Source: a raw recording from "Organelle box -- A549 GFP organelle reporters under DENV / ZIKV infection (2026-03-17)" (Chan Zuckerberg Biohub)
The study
Live A549 human lung adenocarcinoma cells, each well carrying one GFP-tagged marker, were imaged in 3D every 6 h on a spinning-disk confocal, either uninfected or infected with Dengue or Zika virus. For this marker the record lists uninfected fields (wells A4, B4) and Dengue fields (well C4).

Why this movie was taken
It is one of 17 uninfected control fields for this marker, from well B4, for comparison with infected wells; it was not chosen for what it shows and may be uneventful. Left panel: GFP-tagged SLC3A2, a plasma membrane marker, as a maximum projection that may not span the cells' whole depth, gamma 0.7, fixed contrast; the brightest parts can saturate. Right panel: label-free phase of the same field, one plane. No virus was added and no channel reports infection. There are five frames, at 0, 6, 12, 18 and 24 h after the first; 0.353 µm per pixel. Cells can move, divide or detach unseen between frames. Bleaching, drift and focus are uncorrected. Fields of one well may overlap.

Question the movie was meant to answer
Without virus, do cell number, shape, arrangement and the SLC3A2 signal change over 24 h, and if so, how?

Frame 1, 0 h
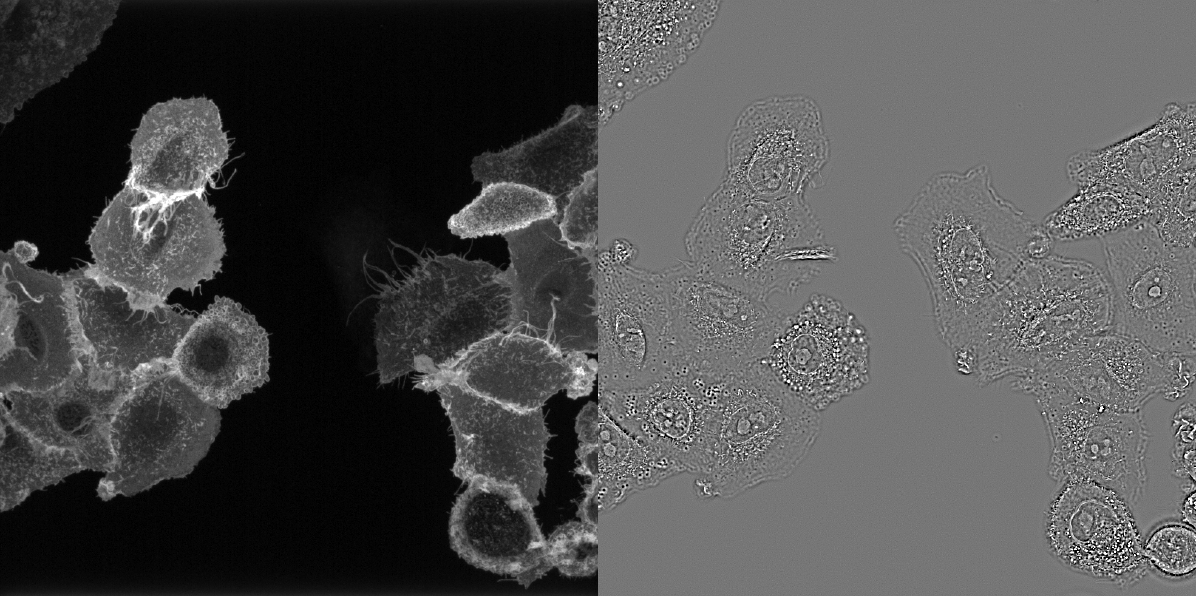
SLC3A2 (CD98hc, 4F2hc) is a single-pass glycoprotein that partners with light chains such as LAT1 and xCT to carry amino acids across the plasma membrane, and it also binds β-integrins and supports adhesion signalling [PMC10562705]. Its GFP tag therefore outlines the surface of these A549 cells, which are adherent, motile and proliferative. With no virus added, the field tests how much growth, movement and marker change occur at baseline over 24 h.

The cells now form two loose islands separated by bare substrate, at least 18 µm wide, so they have room to spread and divide; the edge of a large, dim cell or cells enters at one corner. SLC3A2 covers cell surfaces and fine protrusions, probably microvilli and filopodia or retraction fibres. It is brightest where neighbours meet, as between the two uppermost cells of the left island; stacked or folded membrane in the projection probably adds to this, so it need not mean recruitment. Regions over many nuclei are darker, most of all in the tallest cells, probably because the projection misses the raised membrane there.

The cells differ widely. One well-spread cell facing the gap is clear in phase but almost lacks GFP, so it probably expresses little reporter. A cell in the left island is packed with SLC3A2-lined rings that match phase vesicles toward its margin, either blebs or vacuoles. At the lower edge of the right island, a tall, rounded cell keeps an intact nucleus and nucleoli, so it is in interphase and probably still spreading. The smooth refractile sphere beside it, cut by the field edge, is the better candidate for mitosis, though no chromosomes are resolved.

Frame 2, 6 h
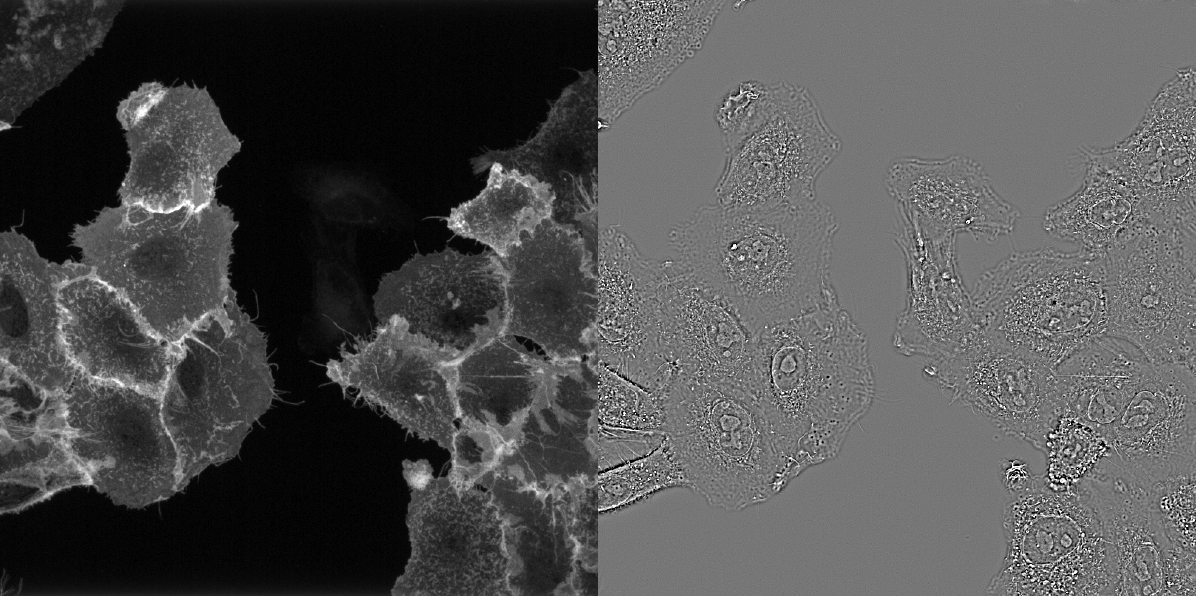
The cells use these 6 h to spread and tighten contacts, as expected of healthy A549 cells settling on open substrate. In the left island, SLC3A2 now traces narrow, nearly continuous borders, and the fibrous tangle between the two uppermost cells has become a single thin seam. Opposed membranes probably lie closer and more upright, so the bright seams need not mean more SLC3A2. The ring-filled cell is gone; a flat, smooth cell with few vesicles occupies its place and is probably the same cell, which would favour transient blebs over lasting vacuoles.

The almost GFP-negative cell has been replaced by two smaller, connected, equally dim cells. Division is the likeliest explanation, since daughters would inherit the low expression, but mitosis was not caught. Their faint signal is diffuse around each nucleus rather than on borders or microvilli, so it could be internal reporter or autofluorescence, with little tagged SLC3A2 at the surface.

In the right island, the compact spindle-shaped cell has flattened, and neighbours meet along overlapping, protrusion-rich edges. One small, granular cell among them may be rounding up or dying. The gap stays open, but cells have gone from covering about half of the field to about 60%, and the narrowest space between the islands has shrunk from about 18 to 5 µm, so spreading already advances alongside rearrangement.

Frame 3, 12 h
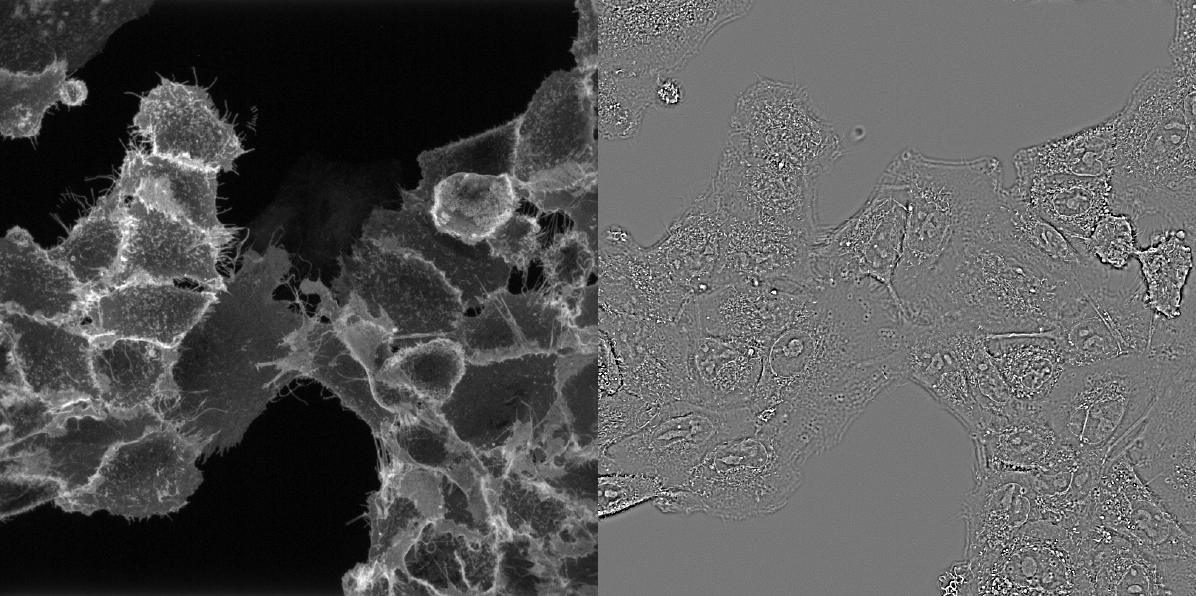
The two islands have joined across the middle of the gap, mainly by cell spreading. The right-hand cell of the left island, its nucleus nearly in place, has pushed out a broad lamella, probably driven by Rac/Arp2/3 actin assembly. SLC3A2 is dim and even there with few microvillus-like speckles, as expected of one thin, smooth sheet. Right-island cells have advanced to meet it, and their protrusions overlap it through ragged filopodia instead of a straight seam, suggesting a young contact.

The almost GFP-negative pair has flattened side by side above this bridge. Both remain dim, supporting inherited low expression and showing that GFP alone would miss occupied substrate.

Both islands now hold more, smaller cells, consistent with division. Immigration contributes too: a GFP-positive cell has crawled in from the left edge, beneath the large dim corner cell, where only a tip showed at 6 h. Several right-island cells are compact with bright SLC3A2 rims, probably because their membrane is taller or more folded; two neighbours joined by a narrow neck are refractile in phase and could be post-mitotic, poorly attached or dying. The small granular cell seen at 6 h cannot be traced.

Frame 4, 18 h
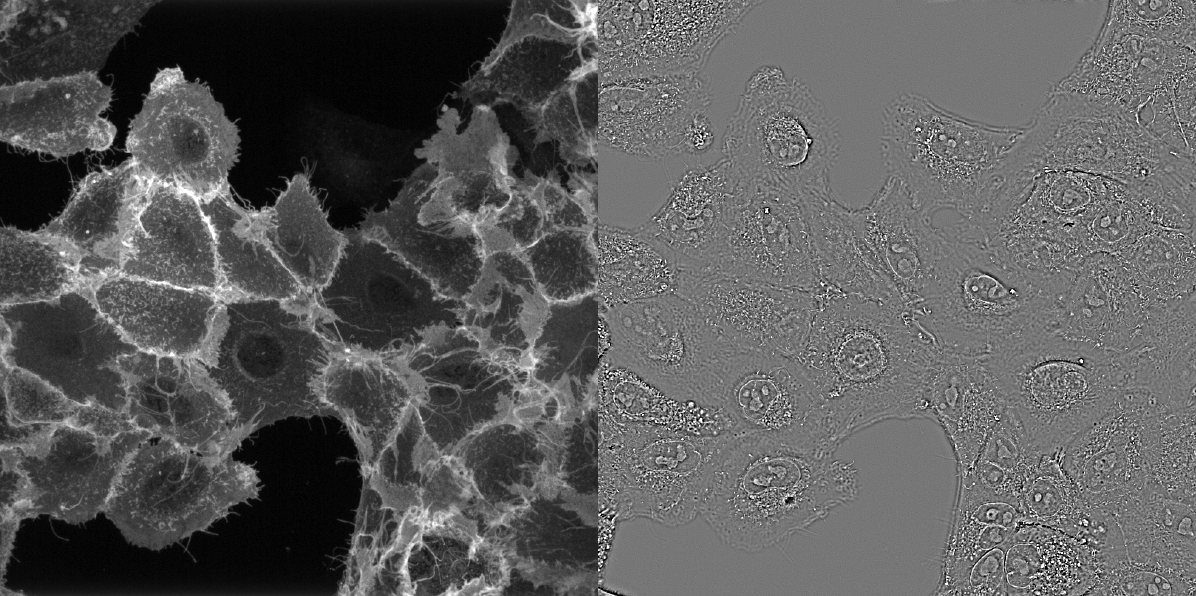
The bridge is maturing from a thin lamella into tissue several cells wide. The lamella-forming cell's nucleus, probably the same one, has moved about 23 µm toward the right island in 6 h and now lies beneath the bridge at the left island's old edge, suggesting that actomyosin pulled the cell body after its leading edge. That nucleus has also changed: the single large nucleolus seen at 12 h is no longer distinct, the interior looks granular, and a ring of granules surrounds it. The cell could be preparing to divide, but chromosomes are unlabelled.

Two neighbours with brighter SLC3A2 have filled the bridge's upper side, their nuclei within the former gap. Long fibres still link the cells where the islands meet, so those contacts are still being remodelled, while the left island's central cells share straight seams and keep speckled, probably microvillus-rich tops.

Only one almost GFP-negative cell is still clearly recognisable, flattened at the upper gap; its partner may have moved or been covered. The cell that entered from the left edge has spread further in. The right island's two refractile cells have given way to flatter cells with clear nuclei, making temporary rounding likelier than death, though identities are uncertain. The lower gap has narrowed by about a third. SLC3A2 remains at cell surfaces, with no obvious internal redistribution.

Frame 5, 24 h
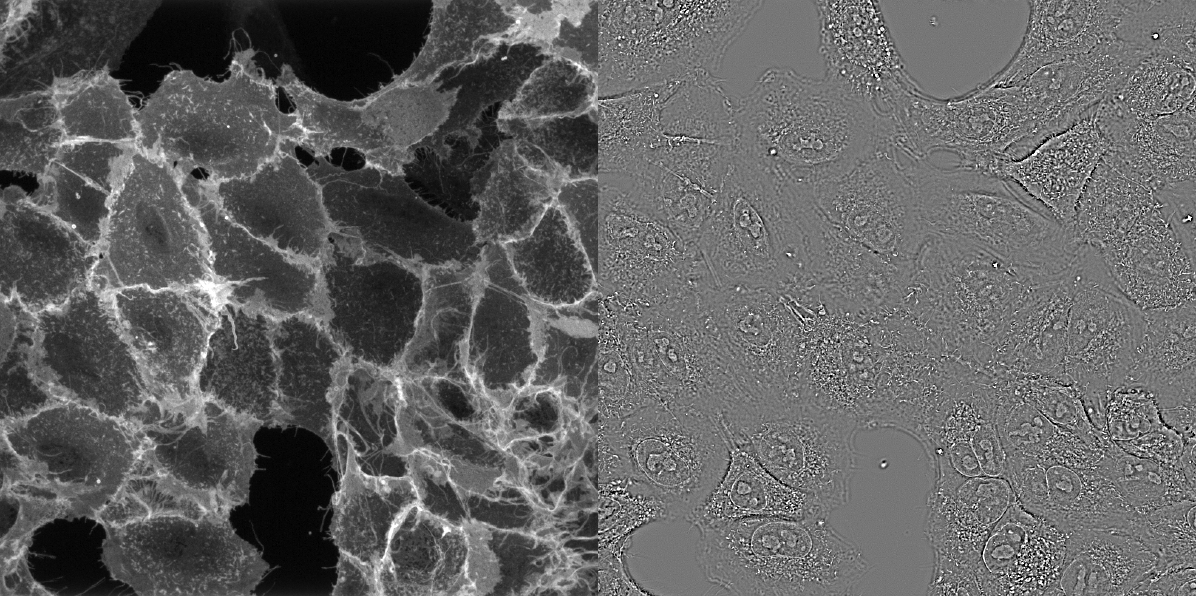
The cells have nearly closed the sheet, covering about 92% of the field, and the bridge now resembles the rest of the monolayer. Its cells are broad polygons meeting along mostly continuous SLC3A2-rich seams, where long fibres crossed at 18 h, so the young contacts have probably matured through cadherin adhesion and cortical tension. Where the lamella-forming cell with the granular nucleus lay, two similarly dim, finely speckled cells now share a straight seam. That cell has probably divided, although only one nucleus is clear in phase and a neighbour could have moved in. Cells from both sides now span the upper gap along a smooth, concave edge, perhaps held taut by an actomyosin cable. Below, advancing cells have split the remaining opening into smaller pockets.

Two phase-visible cells are dim. The elongated one in the upper gap matches the earlier pair. The angular one, wedged beneath fringed neighbours, is about twice as bright, close to a dim right-island cell seen at 12 h, so it need not be the missing partner.

The lower right stays crowded and fibre-rich, so maturation is uneven. Over 24 h, uninfected cells spread, joined and roughly doubled in visible number, though migration contributes and no mitosis was caught. SLC3A2 stayed at cell surfaces; its pattern changed mainly with cell shape and contact, and its typical projected signal over cell-covered area rose by about 30%.

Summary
SLC3A2 partners with amino-acid transporters and integrins at the plasma membrane, so its GFP tag follows the surface as A549 cells spread, crawl and make contacts. At 0 h, the cells formed two islands separated by bare substrate. By 6 h they had flattened, SLC3A2 traced narrow borders in the left island, and the narrowest gap had shrunk from about 18 to 5 µm. By 12 h a cell from the left island had extended a dim, smooth lamella into the gap, and right-island cells met it through ragged filopodia. By 18 h this cell's nucleus had followed by about 23 µm and other nuclei lay in the former gap, although fibres still crossed the young contacts. By 24 h two cells sharing a seam stood where the lamella cell had been, probably after it divided, the bridge was a polygonal sheet with SLC3A2-rich seams, and only small openings remained. Actin-driven spreading and cadherin adhesion probably powered this closure; neither was labelled. More, often smaller cells suggest proliferation alongside migration. SLC3A2 stayed at surfaces, brightest at borders, folds and protrusions, where stacked membrane may raise the projected signal.

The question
Largely answered for this field. Cell number rose, from about 20 cells or partial cells at 0 h to about 45 nuclei at 24 h by eye, but no mitosis was caught and at least one cell visibly crawled in across the field edge. Covered area rose steadily, about 50, 60, 69, 81 and 92% at the five time points. Shape and arrangement changed clearly: loose islands (0 h) tightened (6 h), joined (12 h), thickened at the bridge (18 h) and became a nearly continuous, unevenly packed sheet (24 h). SLC3A2 spread with the cells and became organised into borders, with no obvious internal redistribution. The median projected signal over cell-covered area rose by about 30%, and by 44-70% in three other uninfected fields of this marker, so a rise with crowding is ordinary here and must be allowed for when judging infected wells. Per-cell abundance still cannot be judged, because the shrinking share of dim cells, projection depth, membrane folding, saturation and bleaching affect brightness.

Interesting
1. Almost GFP-negative cells persist: one at 0 h, a connected pair at 6 and 12 h, one at 18 h, and an elongated one at 24 h; a second, angular cell at 24 h is about twice as bright and may be unrelated. At 6 h the pair's faint signal surrounds the nuclei instead of marking the surface. This could mean inherited silencing or loss of the tag, with some autofluorescence. Low GFP is clear, and another uninfected well also holds a dim cell; lineage is moderately likely. Track every few minutes, then sort dim cells, genotype them and stain total SLC3A2.

2. A large, dim cell, or cells, at the upper-left corner stays put while neighbours rearrange, its free edge advancing only about 10 µm between 6 and 24 h. It could be a polyploid or senescent cell. Persistence is fairly sure, but the cause is a guess, since most lies outside the field. Image a wider area with DNA, p21 and β-galactosidase staining.

3. The crowded lower-right cells stay fibre-rich at 24 h while the bridge has smooth seams. They could be overlapping or still exchanging neighbours, so density alone may not mature contacts. The contrast is clear, the cause uncertain. Use full z-stacks with E-cadherin and F-actin labels, and compare plating densities.

